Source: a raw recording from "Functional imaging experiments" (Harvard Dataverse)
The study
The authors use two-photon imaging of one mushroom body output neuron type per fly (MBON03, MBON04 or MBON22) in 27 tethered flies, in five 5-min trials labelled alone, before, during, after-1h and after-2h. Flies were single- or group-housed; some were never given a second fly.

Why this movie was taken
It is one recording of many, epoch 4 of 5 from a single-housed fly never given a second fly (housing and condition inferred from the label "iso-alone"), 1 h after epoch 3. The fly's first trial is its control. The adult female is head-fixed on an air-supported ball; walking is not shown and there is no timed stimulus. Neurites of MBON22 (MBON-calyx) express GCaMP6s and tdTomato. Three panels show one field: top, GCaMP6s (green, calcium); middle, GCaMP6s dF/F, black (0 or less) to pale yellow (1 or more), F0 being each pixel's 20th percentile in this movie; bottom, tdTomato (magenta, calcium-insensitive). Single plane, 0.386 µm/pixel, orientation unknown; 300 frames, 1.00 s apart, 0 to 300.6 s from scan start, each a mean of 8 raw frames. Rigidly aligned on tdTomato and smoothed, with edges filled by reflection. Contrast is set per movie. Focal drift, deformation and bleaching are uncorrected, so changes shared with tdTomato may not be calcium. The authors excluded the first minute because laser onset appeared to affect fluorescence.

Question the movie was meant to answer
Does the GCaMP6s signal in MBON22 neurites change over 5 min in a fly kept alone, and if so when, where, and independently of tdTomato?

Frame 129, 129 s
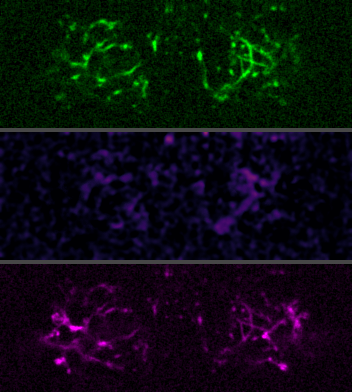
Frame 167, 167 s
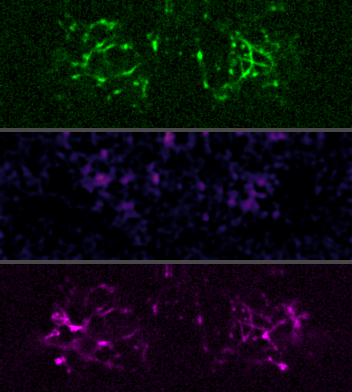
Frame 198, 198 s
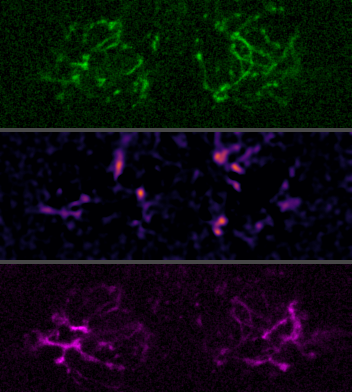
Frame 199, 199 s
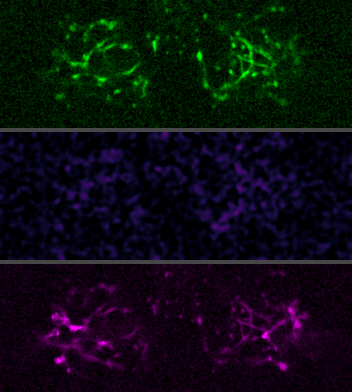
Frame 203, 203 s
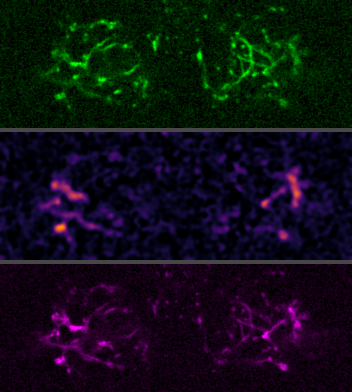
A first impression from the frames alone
Quiet state of about 90 s with an abrupt, bilateral exit in a fly given no stimulus. Seen: outer dF/F fades between about 93 and 112 s, stays near zero to 197 s, then returns to half or more of scale by 203 s in both arbors with matching tdTomato. Entry is gradual and fluctuating; exit takes seconds. My notes say the longest comparable low in this fly's other examined trials was about 20 s. Inference: this asymmetry resembles a switch in internal state, such as drowsy or immobile to aroused, more than random fluctuation of drive. A rest-like episode in an isolated fly would matter for the study, because a trial mean would then reflect how long the fly was quiet rather than social history.

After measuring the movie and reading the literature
Outer neuron branches slowly dim, then abruptly recover
Once in five recordings of one fly, calcium in the outer branches on both sides of the brain slid down over about 90 seconds and returned in about 4 seconds, but without a record of the fly's behaviour we cannot say whether it was resting.

The tests that matter most could not be run: there is no treadmill trace or video of this trial here, and no other fly. The cause is therefore untested, and everything below is one event in five trials of one fly.

The event itself is real. I drew the outer branches from two other trials, so the region was not chosen to show the effect. Their green-to-red ratio slides from 0.63 at 70 s to 0.26 at 171-190 s and is back at 0.61 by 201 s; the fall fits a 52 s decay and the return takes 4.4 s. Green halves while tdTomato falls by 2-6%, and the tdTomato image is steady during the return. tdTomato components do explain 59% of the outer signal when fitted to all frames, but fitted outside the low they predict 0.54 where 0.27 is seen. Left and right follow each other at r = 0.99. Inner branches do not follow here, although in trial 2 they partly do.

The flat floor is a display effect: the ratio keeps sliding. Averaging and alignment could not produce the change. The period is also less exceptional than first stated: longest lows elsewhere are 54, 66, 47 and 21 s, not about 20 s, though shallower. Against random signals with the same spectrum, 91 s is nominally long (p = 0.014, about 0.07 for five trials); the other four are ordinary.

Is it a switch of state? The asymmetry in this movie is carried by the one exit: without it, skew falls from 1.13 to 0.13. Trials 2 and 3 show asymmetry, trials 1 and 5 do not, and in trial 2 inner branches share it. A large excursion of a shared drive remains the most likely account.

Was the fly resting? Unknown. A brain displacement precedes the return, but only 1 of 7 in this movie was followed by a rise. Jitter of the tdTomato image correlates inversely with the outer signal in four of five trials, which I first read as movement during the low. In this movie that does not survive: late high periods have as much jitter as the low, and the correlation vanishes outside it. Jitter shows no sign of stillness, and no more. The sleep role of MBON-calyx is also unsettled.

Outer branches have about a quarter of the inner green/red ratio and may belong to another cell. The nearest print is slow spontaneous level switching in central complex regions; I found nothing for MBON22, and could not find the source paper.

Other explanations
1. Rest or drowsiness ended by arousal, 25%. For: long low, abrupt exit, brain displacement at frames 197-198 just before it. Against: of 7 displacements in this movie only 1 was followed by a rise; over 23 in five trials the mean change is 0.02, and about 0.004 without that one. Residual tdTomato jitter is not lower in the low (medians 0.0450 low, 0.0423 high). Sign unclear: MBON-calyx activation promoted sleep in a first screen and was not replicated.
2. An active state (walking, struggling) with these branches suppressed, 15%. For: central jitter correlates inversely with the outer signal in 4 of 5 trials (r -0.25 to -0.55). Against: in this movie it comes only from differences between blocks; high blocks at 222-245 and 245-290 s have jitter as large (0.0469, 0.0439) as the low (0.0458, 0.0446), and the correlation vanishes outside the low (0.08); it is marginal in E1-E3 at other scales and absent in E5. Too weak to argue for movement.
3. Large excursion of a fluctuating shared drive, no separate state, 55%. For: 1 event in 5 trials, lows of E1, E2, E3 and E5 all within surrogate range (p 0.18-0.77). Against: this one is nominally outside it (p = 0.014).
4. Focus, deformation or bleaching, <5%.
5. Outer branches are another labelled cell type, about 40%, compatible with 1-3. For: green/red about a quarter of inner. Untested.

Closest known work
Nearest opened: PMC6395010, flies on a ball; spontaneous slow switches between up and down levels in a nodulus and contralateral protocerebral bridge, seen with a voltage sensor, and a global rise with walking. Same: unprompted slow level changes. Differs: other neurons and sensor. What is left as new: a bilateral low of this kind in an MBON22-labelled arbor, confined to outer branches, in one fly.
PMC10168698 (opened): activity rises with walking in most regions; some serotonin neurons are inhibited. No MBON22 result in the passages read.
PMC4273436 (opened): MBON-calyx driver among sleep-promoting hits in a primary screen; MB242A not replicated. No ongoing activity in the passages read.
PMC7606933 (opened): bumblebee mushroom body extrinsic neurons follow behavioural state; spikes, other species.
PMC7582864 (opened), PMC13122709 (opened), PMC8501079 (opened): social experience and sleep circuits; no matching signal in the passages read. PMC10945696 (opened): no match for MBON22 or calyx.
PMC4637407 (abstract only).

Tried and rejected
Focus or bleaching as the cause. Repeated frames: none; saturation 0.1%. Display: the flat "near zero" floor does come from the dF/F baseline (20th percentile of the movie); the slide and return do not, as they are in green/red directly. Averaging of 8 raw frames and rigid alignment could not make a 90-s outer-only green change; averaging limits timing to 1 s, so left-right lag below that is untested, and a single plane means tissue outside it is unseen.
Rejected after checking: my own claims that raised jitter argues against rest, and that this movie shows repeated sawtooth events apart from the one exit. Also rejected: movement as a general trigger of rises; spread between branches at the exit.

